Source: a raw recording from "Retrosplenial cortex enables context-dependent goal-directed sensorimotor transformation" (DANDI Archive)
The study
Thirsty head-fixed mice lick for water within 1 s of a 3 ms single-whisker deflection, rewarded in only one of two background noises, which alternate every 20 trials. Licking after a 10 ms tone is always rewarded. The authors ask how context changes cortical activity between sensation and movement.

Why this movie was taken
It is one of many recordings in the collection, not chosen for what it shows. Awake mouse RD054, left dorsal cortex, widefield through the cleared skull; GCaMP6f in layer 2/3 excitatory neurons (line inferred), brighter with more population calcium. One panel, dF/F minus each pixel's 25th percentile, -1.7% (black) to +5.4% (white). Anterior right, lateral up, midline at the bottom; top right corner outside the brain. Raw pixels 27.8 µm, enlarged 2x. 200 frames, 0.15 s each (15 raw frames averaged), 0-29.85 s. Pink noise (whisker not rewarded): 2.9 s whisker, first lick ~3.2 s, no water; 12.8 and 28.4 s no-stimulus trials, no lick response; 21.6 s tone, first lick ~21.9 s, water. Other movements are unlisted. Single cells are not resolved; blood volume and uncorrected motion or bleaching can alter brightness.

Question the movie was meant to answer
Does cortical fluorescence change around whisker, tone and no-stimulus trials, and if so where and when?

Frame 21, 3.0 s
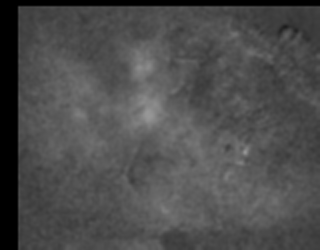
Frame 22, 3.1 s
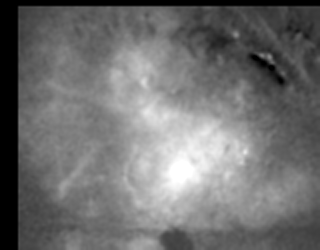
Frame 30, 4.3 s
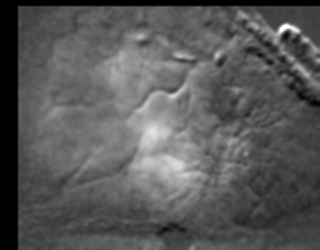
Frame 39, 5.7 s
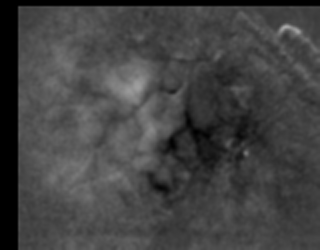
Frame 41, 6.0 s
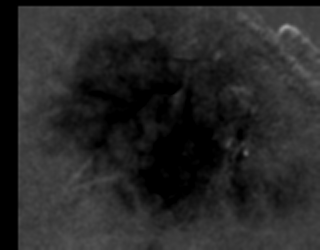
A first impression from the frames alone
Delivered touch and self-generated bouts light two different, repeatable pairs of parietal foci. Seen: at 3.0 s, before the first lick, two foci lead. In the lick and movement bouts at 3.3, 17.9, 22.1, 24.6, 28.2 and 29.6 s, lateral parietal foci return to mostly the same other sites, about 0.3-0.5 mm away, during or after the central response. Known: barrel cortex is somatotopic, and self-motion engages many whiskers, the face and the body. Inference: the second set may carry reafference from other whiskers, face or forelimb, so place as well as timing could separate delivered touch from movement. There is only one touch in this movie.

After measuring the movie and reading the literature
Touch and movement light different cortical spots, partly
In one mouse, flicking a single whisker lit the same two spots of touch cortex in two recordings, while bouts of activity reliably lit one other spot nearby, but the main touch spot also lit in some bouts, so location alone separates the two only in part.

The claim needed four tests. Pose-aligned averages, a limb/face map and motion or blood correction could not be run: the files give only dF/F. The fourth, choosing bouts without looking at parietal cortex, came out partly against it.

Touching one whisker should light a patch of primary (wS1) and of secondary (wS2) touch cortex. It did in 3 of 3 touches, over two recordings of one mouse, at sites agreeing within about 4 display pixels, with and without a lick. With sites fixed from the first recording, at most 0.2% of 918 equal-offset site pairs in the second scored as high. The second S2 spot was weak, part of the first S1 spot was rising before the touch, and one unstimulated frame outranked one touch in time.

The bouts do not light a clean second pair. In eight bouts picked from anterior-medial brightness, a posterolateral focus appears in 7 of 8 and in 71% of bout frames against 13% elsewhere, beating every time shift. In the held-out recording it appears in 4 of 10 bouts, again beating every shift at that threshold. A medial focus appears in 7 of 8 bouts, but is also common outside them (58 vs 29%, shift p 0.053) and does not repeat as bout-linked in the held-out recording. A middle focus is not bout-linked. The touch S1 site is itself lit in 31% of bout frames, as often as the top 5% of random sites; the touch S2 site in 2%. Thus location separates touch from bouts on the S2 side only, in one mouse. The bout maps' similarity (median r 0.60) barely exceeds the random 95th percentile (0.56), in frames chosen for their foci.

Could processing produce it? Averaging 15 frames (0.15 s) blurs touch with the start of licking at ~3.2 s in main, but not in the no-lick recording. Baseline subtraction per pixel sets levels, not repeated focus positions. The two excerpts are about 30 s each, so rates may not generalise. Uncorrected motion shapes lick frames; low-motion bouts and the GFP control argue against it as the main cause. My band-pass favours small foci.

Seen: the sites and their timing. Untested: movement, reafference and area names. Contact by other whiskers is unlikely, since all but C2 were trimmed. The distance is uncertain: at the stated scale the touch spots are 0.60 mm apart, whereas published C2 spots are about 1.30 mm apart, so 0.3-0.5 mm may be nearly doubled.

The nearest opened paper, PMC6972923, makes displaced S1/S2 foci expected from body maps. The source paper reports the touch pair. What remains is one repeatable posterolateral bout focus in one animal.

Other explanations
1) Spontaneous or arousal-linked motifs rather than movement feedback: about 30%. For: 28.2 and 29.6 s bouts have no listed lick and low edge motion; posterolateral focus also in the quiet session. Against: it is also strong in both lick bouts.
2) Posterolateral focus is auditory/association cortex (tone, lick sounds) rather than S2: about 20%. For: posterior to functional wS2; functional touch sites sit about 30 px anterior to the atlas anchors, so naming is uncertain. Against: lit in bouts with no tone.
3) Motion or blood as main cause: about 7%. For: no correction, relief strong at 3.3, 22.05 and 24.6 s. Against: present in low-motion bouts (8.7, 28.2, 29.6 s), low in GFP at that site.
4) On the S1 side, the same broad activation shifting within barrel cortex, not two representations: about 35%. For: touch S1 lit in 31% of bout frames, other5 f155 vs bouts up to r=0.31. Against: separate local maxima 26 px apart.
5) Pre-existing spontaneous event contributes to the touch focus in main f19-21: true in part, does not explain other5 f21 and f155.

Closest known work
Nearest: PMC6972923 (opened, passages): passive single-whisker VSD maps give mirror S1/S2 maps, C2 in S2 350 µm rostral and 1254 µm lateral to S1. Same: two-spot response, place set by body part. Different: no movement. Left as new: one posterolateral site repeatedly lit in bouts, away from the touch S2 site, in two recordings of one mouse.
PMC13313688 (opened, passages): same data, touch pair reported.
PMC8285666 (opened, passages): C2 deflection gives two focal responses (wS1, wS2); later activity includes limb/trunk areas and uninstructed movements; no focus-position comparison seen.
PMC7026117 (opened, passages): spontaneous motifs matched to forelimb, hindlimb and C2 templates, in anaesthesia and quiet wakefulness.
PMC10097678 (opened, passages): widefield forelimb proprioception map, passive displacement.
Not opened, abstracts only: PMC10860602, PMC7665803.

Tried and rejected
Selecting bouts by their foci: circular, replaced by bouts chosen from anterior-medial brightness. That proxy is activity, not measured movement, and its region may share signal with parietal cortex. Site coordinates came from the main movie, so its own hit rates are optimistic; other5 is the held-out test. Single-frame template matching failed as a detector: main f21 tied with f69 (0.45) for the other5 template; other5 f155 second (0.48) to unstimulated f163 (0.54). Tests that could not be run: motion and haemodynamic correction (only dF/F available), pose-aligned averages, body map, trial averages. Literature search on spontaneous-movement widefield maps incomplete: searches ran out.

